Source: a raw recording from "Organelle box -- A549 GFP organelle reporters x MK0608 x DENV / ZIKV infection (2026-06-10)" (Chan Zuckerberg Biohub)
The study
Live A549 human lung adenocarcinoma cells, each well carrying one GFP-tagged organelle marker and one mCherry virus reporter, were imaged with or without dengue or Zika virus, in MK-0608 (an inhibitor of viral genome replication) or its solvent DMSO.

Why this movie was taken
It is one of 9 fields from well 01, uninfected cells in 30 µM MK-0608, a drug-only comparison for the DMSO and Zika-infected wells. Top left: GFP-G3BP1, a stress granule marker, maximum projection that may not span the cells' whole depth. Top right: label-free phase, one plane. Bottom left: mCherry pAL17, a Zika translocation sensor; from general knowledge, not the record, such sensors are anchored in the endoplasmic reticulum and move into the nucleus once the viral protease cuts them. Bottom right: merge, GFP green, mCherry magenta. Spinning-disk confocal, 0.352 µm per pixel. Only 4 frames, at 0, 6, 12 and 18 h after the first, so cells can move, divide or detach unseen. Display gamma is 0.7, the brightest parts can saturate, and bleaching, drift and focus are uncorrected. Fields may overlap and are not independent replicates.

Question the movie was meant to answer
In uninfected cells given MK-0608, how do G3BP1, the sensor and the cells look over 18 h, and does anything change?

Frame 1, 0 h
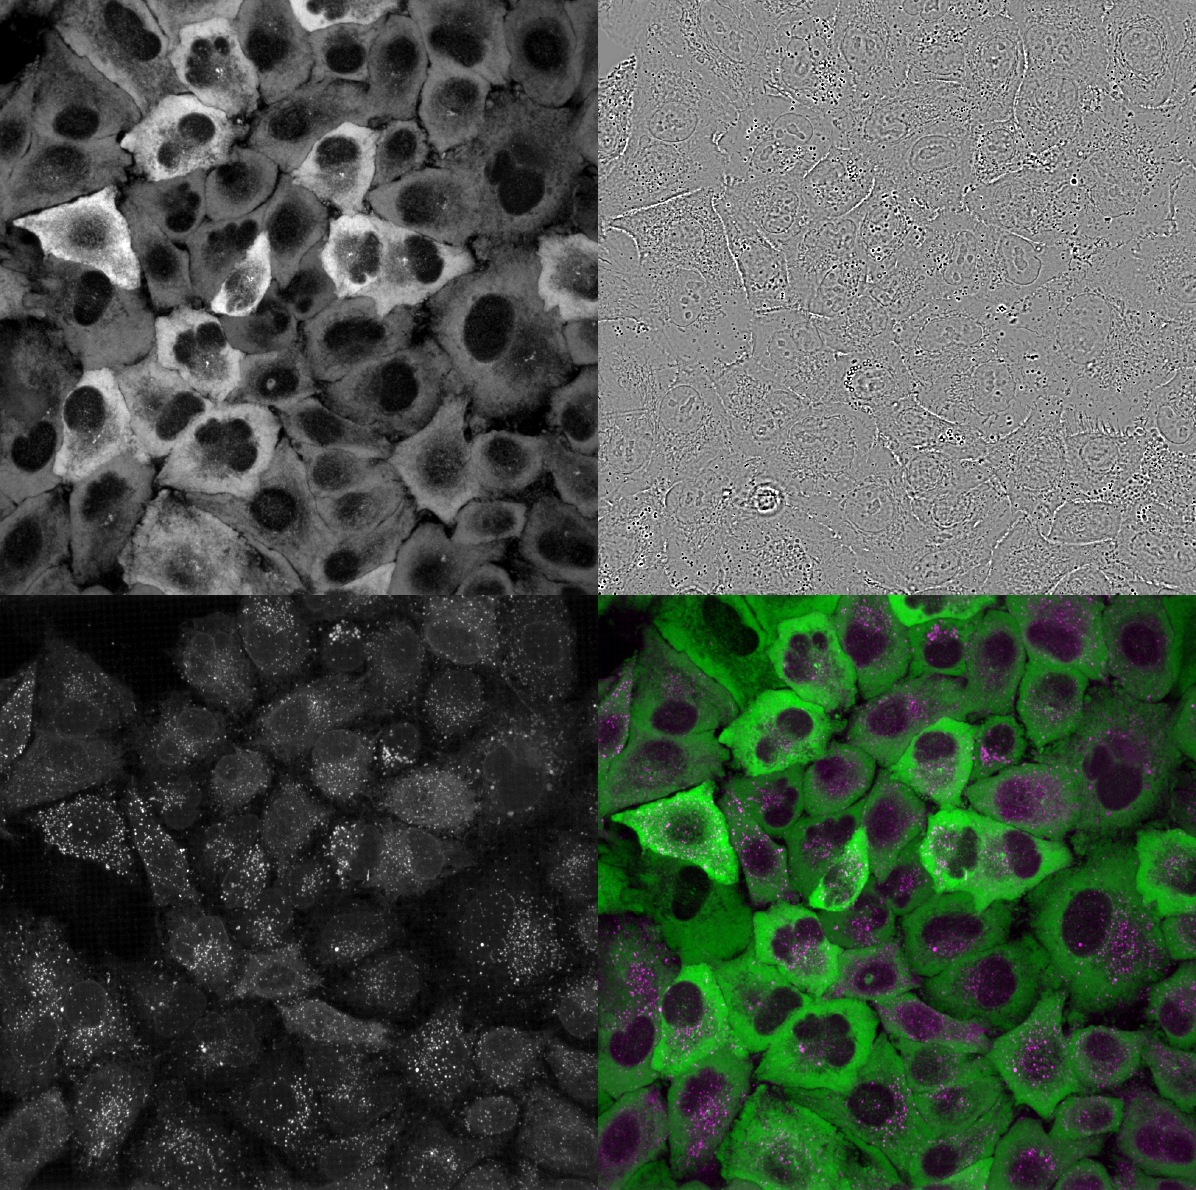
These A549 cells form a nearly confluent epithelial sheet, and their G3BP1 is in its resting state. G3BP1 is an RNA-binding protein that normally stays dispersed in the cytosol; when translation initiation stalls, it condenses with released mRNA into stress granules. Here it fills the cytoplasm evenly and is largely excluded from nuclei, at levels that differ several-fold between neighbours, probably because the tagged protein is unequally expressed. A quarter or more of the cells hold one or a few small juxtanuclear specks, but none shows the many large cytoplasmic granules of a full stress response.

The Zika sensor reports viral protease activity, so without virus it should stay uncut. It appears as cytoplasmic puncta over a faint haze, and its level also varies from cell to cell. In some cells the haze traces the rim of the nucleus, as a protein in endoplasmic reticulum would, because that membrane is continuous with the nuclear envelope. The puncta may be sensor in lysosomes or aggregates. Some nuclei look tinted in the merge, but mainly because G3BP1 is absent there: the haze over nuclei is no stronger than beside them in most cells, so this is not translocation.

Several nuclei are deeply lobed, an abnormality already present at this first time point whose cause one frame cannot give. MK-0608, a nucleoside analogue, targets the viral polymerase, which these cells lack; the series asks whether the drug alone stresses them or shifts the sensor.

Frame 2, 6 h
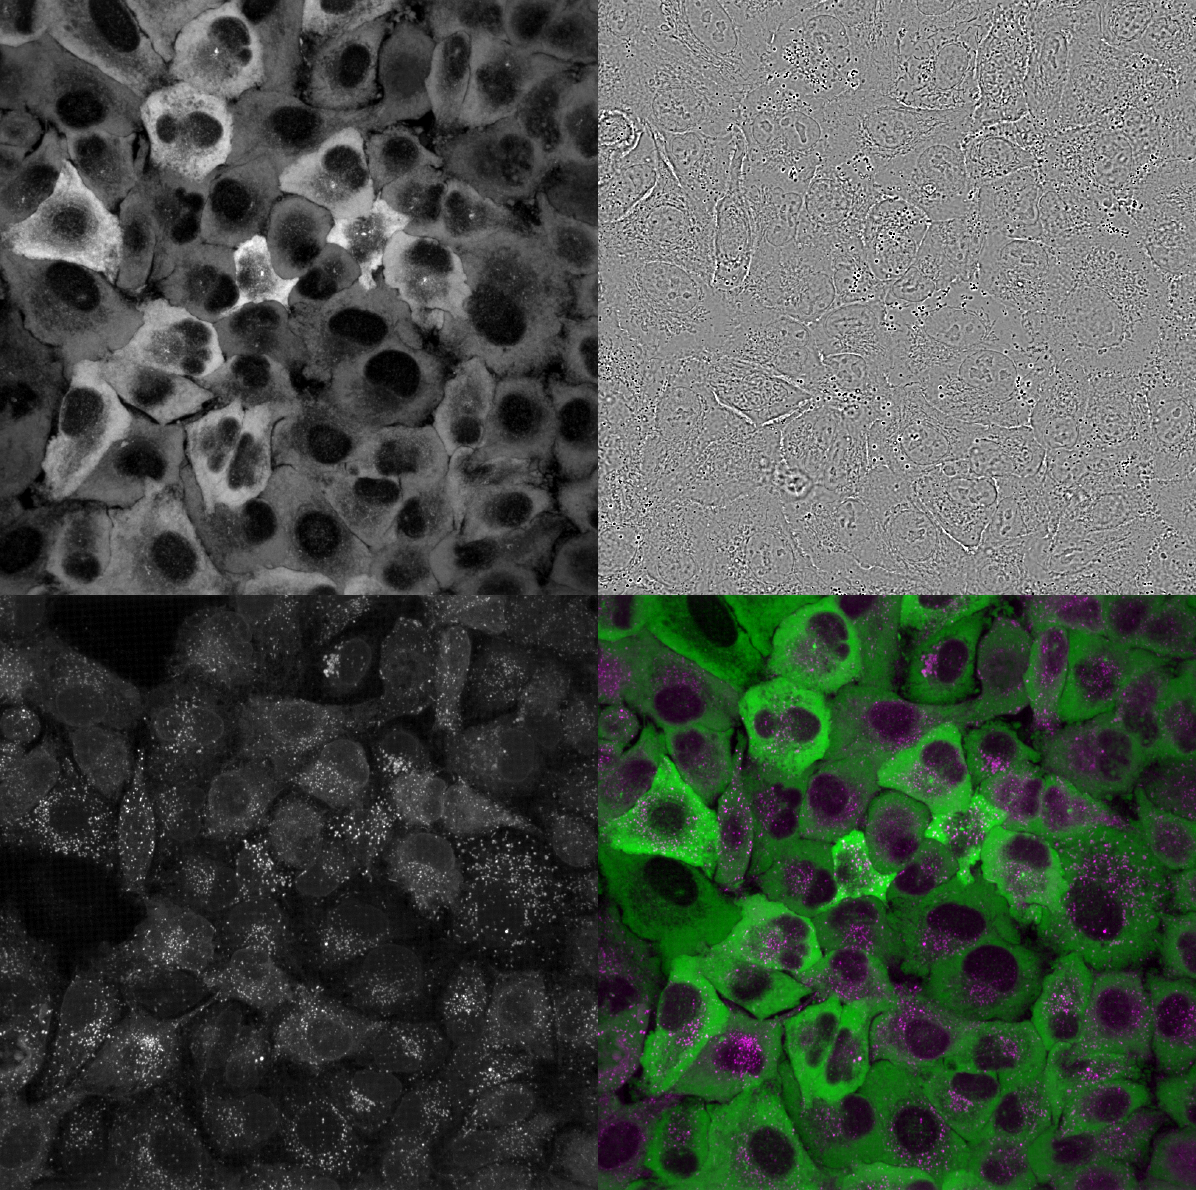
After six more hours in MK-0608, the sheet still shows no stress-granule response, and it is cycling. G3BP1 remains dispersed in the cytoplasm, and specks beside the nucleus stay few per cell, so translation initiation has probably not stalled widely, though granules could come and go between samples. Two cells have lost their sharply bounded nuclei. In one, cut off by the edge of the field, G3BP1 fills the whole cell while the sensor is excluded from a dark ring at its centre, as condensed chromosomes would exclude it, so mitosis is likely; the other is less certain. Nucleated cells have risen from about 60 to about 70, counted by eye.

The cells keep crawling and changing shape: the small spindle-shaped G3BP1-rich cell has become angular, and one of its bright neighbours is now compact, with brighter specks. Contraction could concentrate its G3BP1, so this one cell is weak evidence of stress.

The sensor remains punctate in the cytoplasm without nuclear accumulation, as expected without viral protease. The sensor-poor cells are still dark, which suggests stable differences in expression.

Lobed nuclei persist. Where one G3BP1-rich cell held a single lobed nucleus, two nuclear groups now lie side by side, with a notch in the cytoplasm between them at one end. These could be two daughters still pressed together or one multinucleate cell.

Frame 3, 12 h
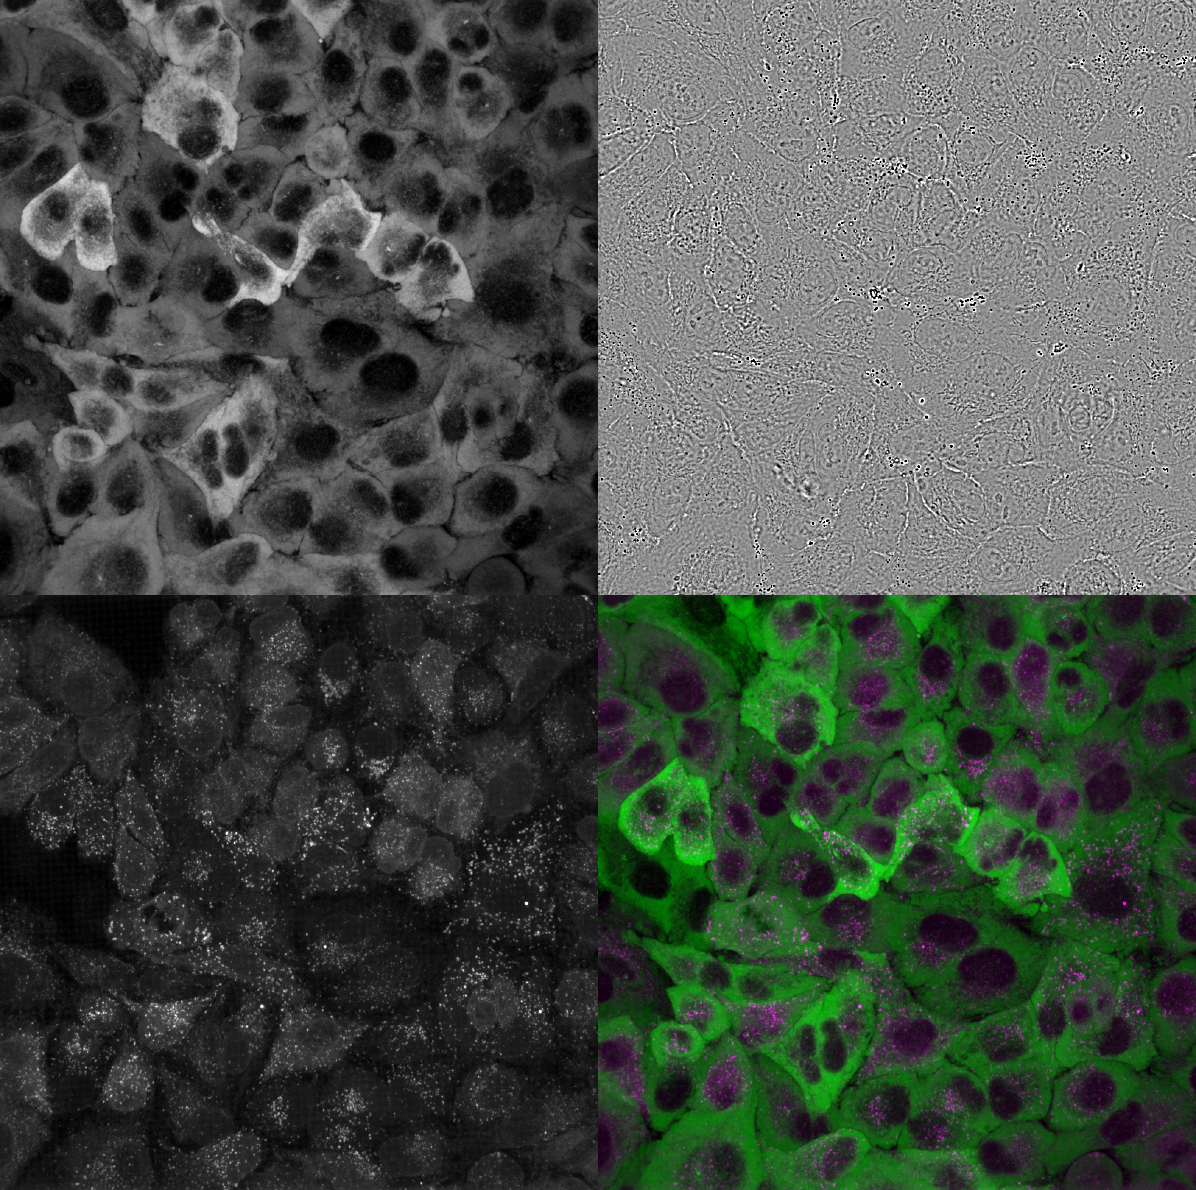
The sheet still shows no drug-induced shutdown, and its cells are dividing. One is caught in mitosis: it has no nucleus, and a dark band about 10 µm long at its centre excludes both the sensor and G3BP1, as condensed chromosomes do. It lies where a G3BP1-rich cell with a lobed nucleus sat at 6 h. Elsewhere, in place of the single G3BP1-rich, three-cornered cell, two smaller cells lie side by side with one nucleus each and equal G3BP1, as daughters sharing a mother's cytosol would. Another large G3BP1-rich cell has likewise given way to two small ones of matching level. One of these is round with a bright rim, so it is more likely a young daughter than a dying cell. Nucleated cells now number about 90.

G3BP1 stays diffuse. In the bright cluster, no cell now has the compact, speckled look seen at 6 h, and its members have stretched or spread. They moved too far to match one by one, but this weakens the suspicion of stress there and favours a transient change in shape.

The two groups of nuclear lobes remain close together with no clear boundary, so multinucleation and apposed daughters are both still possible. Where a sensor-rich cell with one large nucleus sat at 6 h, two small rounded bodies now lie side by side, each with its own dark centre and bright sensor haze; this too is probably a recent division.

The sensor remains punctate without nuclear accumulation, and the sensor-poor patches persist.

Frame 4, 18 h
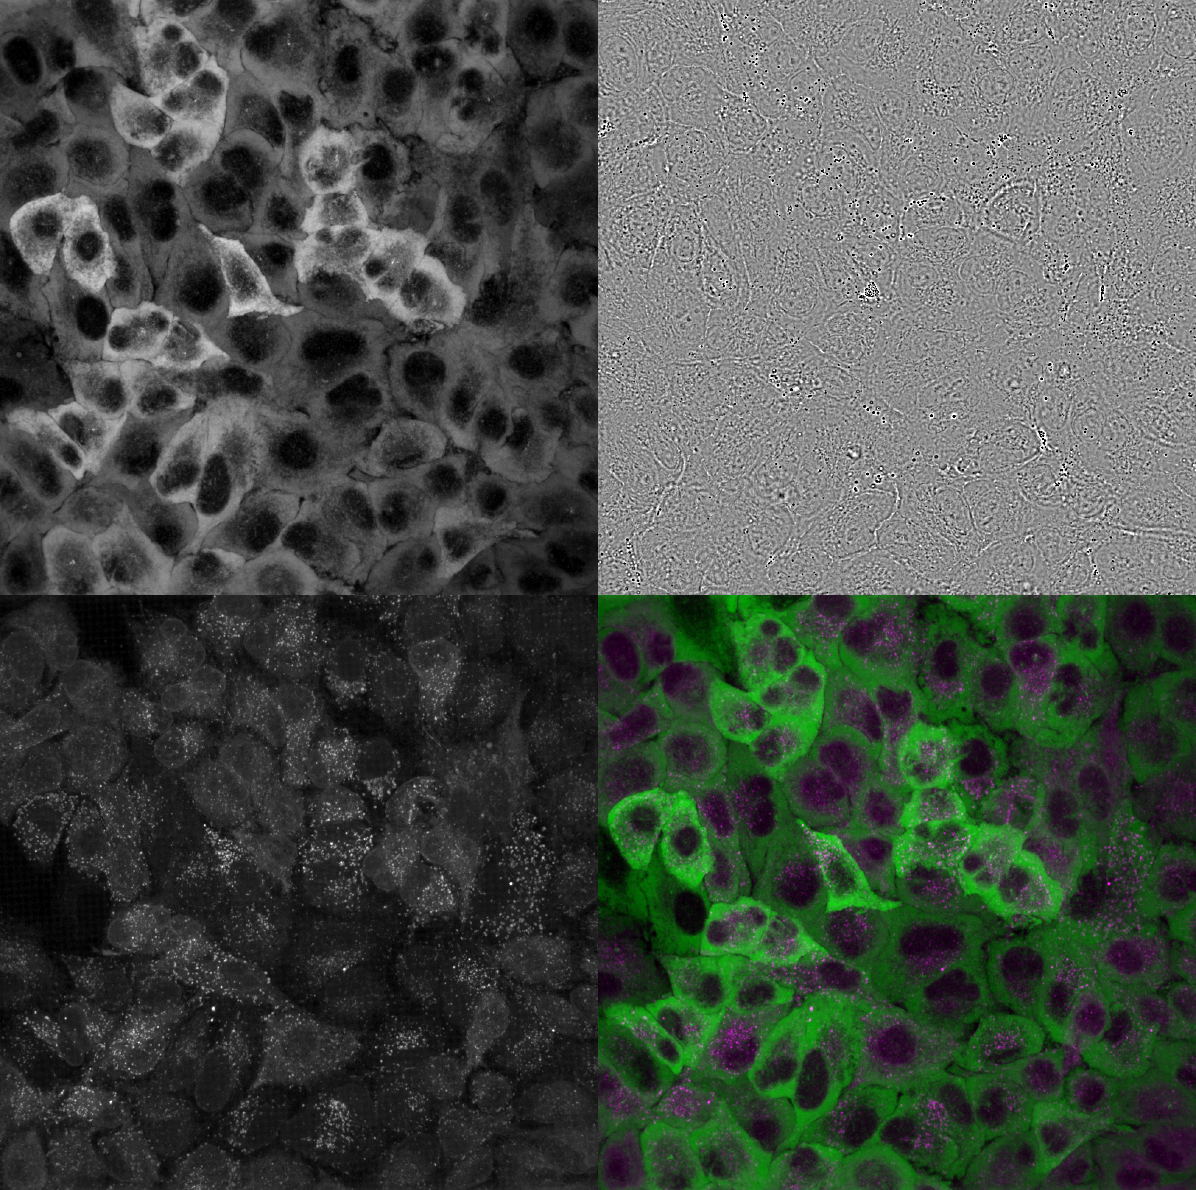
The sheet ends 18 h in MK-0608 more crowded than it began, still motile and without a stress-granule response. About 100 nucleated cells now fill the field that held about 60, and many are smaller. The sheet was almost closed from the start, so division is the main likely source, though cells could also have moved in.

G3BP1 stays dispersed, with only a few specks in some cells. The two presumed daughters remain side by side and equally rich in G3BP1, now parted by a deeper cleft, which supports the division inferred at 12 h. A compact G3BP1-rich pair lies where the mitotic cell was at 12 h and is probably its progeny; the signal looks stronger because the cells are compact, which need not mean more G3BP1 is being made. Another rounded cell now has no clear nucleus and a sensor-free gap at its centre, so it is probably in mitosis.

The small round cell with the bright rim is no longer round, but two small cells with equally high G3BP1 lie in its place, so it probably respread rather than died. The two nuclear groups seen since 6 h are now single nuclei parted by a fine seam and a notch, which favours two daughters over one multinucleate cell. Other lobed nuclei persist.

The sensor stays punctate: its haze over nuclei still matches that beside them, and sensor-poor patches remain. This field gives no evidence that the drug triggers either reporter or stops division.

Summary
These A549 cells form a motile, proliferating, nearly confluent epithelial sheet whose two reporters report different events. G3BP1 condenses with stalled mRNA into stress granules when translation initiation fails; the Zika sensor should enter nuclei only after a viral protease cuts it, as an ER-anchored reporter of this design does [PMC9640912].

At 0 h, G3BP1 is spread through the cytoplasm and largely excluded from nuclei, with small juxtanuclear specks in a quarter or more of the cells. The sensor is punctate over a faint haze that rims some nuclei. Both patterns persist at 6, 12 and 18 h, while cells crawl and change shape.

At 6 h, one G3BP1-rich cell is compact and brightly speckled. No cell in its cluster looks that way at 12 h, so contraction is likelier than lasting stress. The cells also divide. Mitosis-like cells appear at 6 and 18 h, and the clearest at 12 h, where a chromosome-like band excludes both reporters; a compact pair occupies its place at 18 h. Between 6 and 12 h, a three-cornered cell gives way to two smaller cells with equal G3BP1, and at least one other G3BP1-rich cell does the same. Nucleated cells rise from about 60 to 70, 90 and 100, counted by eye.

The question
In uninfected cells given MK-0608, neither reporter visibly switches state. All four frames show dispersed G3BP1 without a widespread stress-granule response, and sensor haze over nuclei stays about equal to that beside them (median ratio 0.95 to 1.07). In a Zika-infected DMSO field the same ratio climbs from about 1.0 to 3.4 and G3BP1 forms large granules, so both responses would have been seen. What changes is the cells: movement, reshaping, repeated division and crowding. Death is unproven.

The movie answers the question well for this field. Two uninfected DMSO fields also show dispersed G3BP1 with small specks, a punctate sensor, lobed nuclei and rising cell numbers, so none of these needs the drug. Mean G3BP1 signal falls by about 18% here and 2 to 11% there; bleaching, dilution and field differences cannot be separated. Six-hourly sampling could miss brief granules, and too few fields and wells were compared to exclude modest effects on growth, nuclear shape or reporter level.

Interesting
1. Several cells have deeply lobed or multiple nuclei, already at 0 h, as in the DMSO fields. One lobed nucleus is replaced by two nuclear groups by 6 h; by 18 h a seam parts them, so these are probably daughters that stayed pressed together, though failed cytokinesis is not excluded. I am confident of the shapes, not of their cause. DNA and lamin labelling, imaging every few minutes, and cells without DMSO or drug would test it.

2. G3BP1 and sensor levels vary independently: sensor-poor cells still contain G3BP1, and these patches persist. Separate transgene silencing or unequal integration could explain this, with daughters inheriting their level. The variation is clear; inheritance is suggested by presumed daughter pairs with matching G3BP1. Lineage tracking or sorting and regrowing the cells would test it; sensor-poor cells might be missed when scoring infection.

3. Uncut sensor sits in bright puncta, while its faint haze rims nuclei as endoplasmic reticulum would. The rim fits an anchored pool; the puncta could be lysosomal mCherry, which keeps fluorescing in lysosomes [PMC3931630], or aggregates. The puncta are certain, their identity unknown. Lysosome and endoplasmic reticulum markers, plus blots for free mCherry, would distinguish them.

